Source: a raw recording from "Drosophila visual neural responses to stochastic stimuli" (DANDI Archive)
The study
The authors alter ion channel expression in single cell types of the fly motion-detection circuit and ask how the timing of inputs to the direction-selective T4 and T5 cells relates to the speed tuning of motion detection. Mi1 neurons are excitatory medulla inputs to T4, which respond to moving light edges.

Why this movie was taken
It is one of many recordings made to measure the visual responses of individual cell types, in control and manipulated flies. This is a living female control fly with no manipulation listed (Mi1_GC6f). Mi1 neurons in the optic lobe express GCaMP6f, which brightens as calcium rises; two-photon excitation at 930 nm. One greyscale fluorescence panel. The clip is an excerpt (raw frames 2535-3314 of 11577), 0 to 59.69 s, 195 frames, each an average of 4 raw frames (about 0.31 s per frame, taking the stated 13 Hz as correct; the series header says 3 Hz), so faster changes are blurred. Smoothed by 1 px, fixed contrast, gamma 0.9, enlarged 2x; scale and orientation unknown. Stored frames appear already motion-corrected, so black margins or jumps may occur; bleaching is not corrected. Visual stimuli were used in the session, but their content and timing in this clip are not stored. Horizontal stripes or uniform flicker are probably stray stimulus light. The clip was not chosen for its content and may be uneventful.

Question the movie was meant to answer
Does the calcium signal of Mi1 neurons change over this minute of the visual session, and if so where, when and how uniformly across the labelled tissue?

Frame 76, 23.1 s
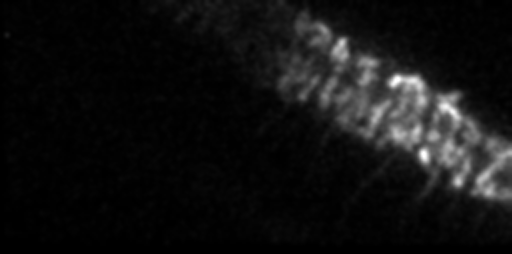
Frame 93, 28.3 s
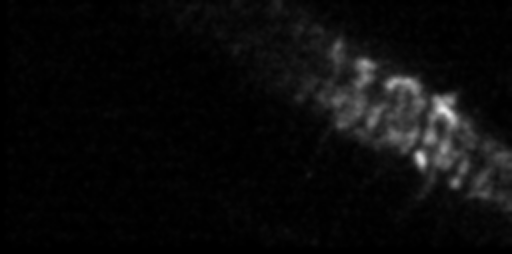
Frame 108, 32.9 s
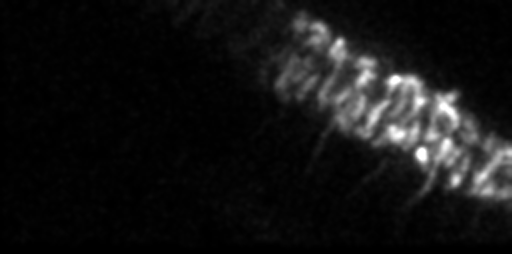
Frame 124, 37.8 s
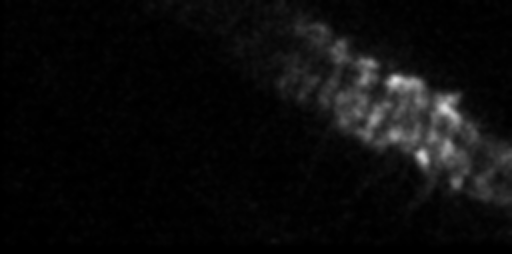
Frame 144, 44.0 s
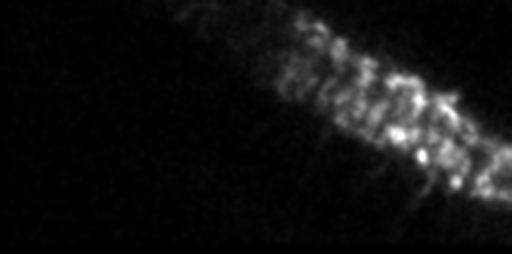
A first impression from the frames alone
A small central rise recurs about 2.5-3.5 s into each low period. Notes: brief rises in the arch and its neighbours were recorded at 19.4, 28.9, 38.5-38.8, 48.9 and 59.1 s. Each was treated as isolated, but together they are spaced 9.5-10.3 s apart and follow falls at 16.0, 26.2, about 36, 46.2 and 56.6 s. The composition varies: near-end columns join or follow in the first, and the 48.9 s rise is mainly the swelling and inner arbors. Inference: Mi1 may show a second, spatially restricted response in the low half of the cycle, such as rebound after hyperpolarisation, a second stimulus element covering only some columns, or network feedback. It could also be movement at a fixed phase.

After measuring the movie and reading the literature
Mid-lull calcium bump: suggestive alignment, not replicated
In one fly, visual neurons in the middle of the imaged strip brightened slightly about three seconds into the quiet half of a ten-second stimulus cycle, as the largest rise in five of six cycles, but no other testable movie repeated this and the alignment may be chance.

The claim that Mi1 gives a second response at a fixed time did not replicate: 0 of 3 testable movies, two controls and one slowpoke fly, show it, although an injected 18% bump is recovered in each. Their planes, regions and perhaps stimuli differ. The decisive test, folding all 11,577 raw frames on the stimulus clock, could not be run on this 780-frame excerpt.

What is seen is this. Mi1 calcium rises and falls about every 10 s. Stray light in tissue-free areas flickers strongly for 5 s and weakly for 5 s, with almost the same mean, so the low period is the low-variance half of a visual protocol (inference). Within it, central columns brighten briefly 3.1-3.7 s after the assumed offset in 6 of 6 cycles, including 8.9 s, which the reader missed. This is the largest rise in 5 of 6; in the last cycle an earlier one at 1.8 s is slightly larger. The rise spans nearly all central blocks and is absent at both ends.

Statistics favour locking within this movie: p=0.009 by circular shift, 0.74 in the high halves, and 0.007 and 0.014 against autoregressive surrogates. But it is one correlated group of columns over six cycles, found by eye. Dropping a cycle can raise p to 0.11, a 0.1 s change in period to 0.07-0.17, jittered epochs pass p<0.05 in 17% of draws, and pair-binned data give 0.48 and 0.15.

Cause is untested. Rebound is disfavoured, because the columns that fall most show no bump. In-plane motion predicts the wrong sign; sharpness is slightly lower at 5 of 6 rises, so axial motion is unlikely but not excluded. Residual flicker correlates weakly with the tissue, yet does not predict these rises. Averaging four frames limits timing to 0.3 s; the short excerpt makes chance alignment plausible.

My judgement, an inference, is chance alignment of ordinary low-half activity (55%), ahead of a real locked response (28%), motion (10%) and flicker alone (7%).

In print, the source paper could not be opened and the record lacks stimulus timing. The nearest opened paper, PMC13211874, shows Mi1 calcium returning to baseline after 5 s full-field light, with no described delayed rise. What would be new is only that delayed, spatially restricted rise, so far in one movie.

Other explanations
1. True fixed-phase second response (network feedback, rebound or a scheduled element seen by some columns), about 28%. FOR: maximum at 3.1-3.7 s in 6 of 6 low halves, largest in 5 of 6; p=0.007-0.014. AGAINST: 0 of 3 other movies, fragile to period and binning. Rebound specifically is disfavoured: the ends, which fall most, show no bump (map r=-0.59). Stray light shows no repeated waveform (mean r=0.10), but light on part of the screen could be missed.

2. Brain movement, about 10%. FOR: axial motion is not measurable in one colour; sharpness is lower in 5 of 6 rises, though brighter frames also tend to be less sharp (r=-0.25). AGAINST: in-plane motion predicts the wrong sign; pattern match does not change consistently; bump map smooth and positive over central columns.

3. Low-contrast flicker alone as full account, about 7%. FOR: correlation with stray light. AGAINST: leave-one-epoch-out fit (overall r=0.34) predicts -0.12 to -0.01 at the rises.

4. Processing: 4-frame averaging or excerpting cannot readily create a 10 s pattern that appears in the centre and not the ends, but averaging blurs short events and limits timing to about 0.3 s; the six-cycle excerpt may well have made chance alignment look regular (inference).

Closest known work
Nearest opened: PMC13211874. GCaMP6f in Mi1, full-field flashes 5 s ON and 5 s OFF: ON transient and plateau, return to baseline at light offset; fast ON and slow OFF receptive field; C2 feedback reduces and sharpens the response. Same: cell, indicator, 10 s period, feedback. Differs: luminance steps rather than changes in flicker variance, and no delayed second rise is described in the text. Left as new, if real: only a delayed rise about 3.2 s after flicker variance drops, in part of the columns, in one movie.

PMC6079023 (opened at keyword passages): L1 stimulation lowers Mi1 calcium; passages returned mention no rebound.

PMC11450186 (opened at keyword passages): gain control in Tm1/Tm9; no comparable Mi1 event in passages returned.

PMC8371135 (abstract only): ON information in the OFF pathway; not this effect.

PMC9474608, the source: could not be opened.

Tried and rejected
In-plane motion as cause: wrong sign. Axial proxies: pattern match inconsistent, sharpness slightly lower in 5 of 6, not decisive. Repeated flash in stray light: none. Stray-light filter predicting the rises: no. End columns as carriers: no. Central signal after subtracting a far-left fit: peak still 3.2 s, p=0.075. High halves as negative control: no locked peak. Pair-binned trace: peak still at 3.2 s but p=0.48 and 0.15. Other movies, whole and by thirds: no repeat, with injected bumps recovered. In 982440 tissue is brighter in the quiet half, opposite to the main movie. Two para movies set aside. My first draft said the on-phase rise was the largest in all six cycles; a check corrected this to five of six.

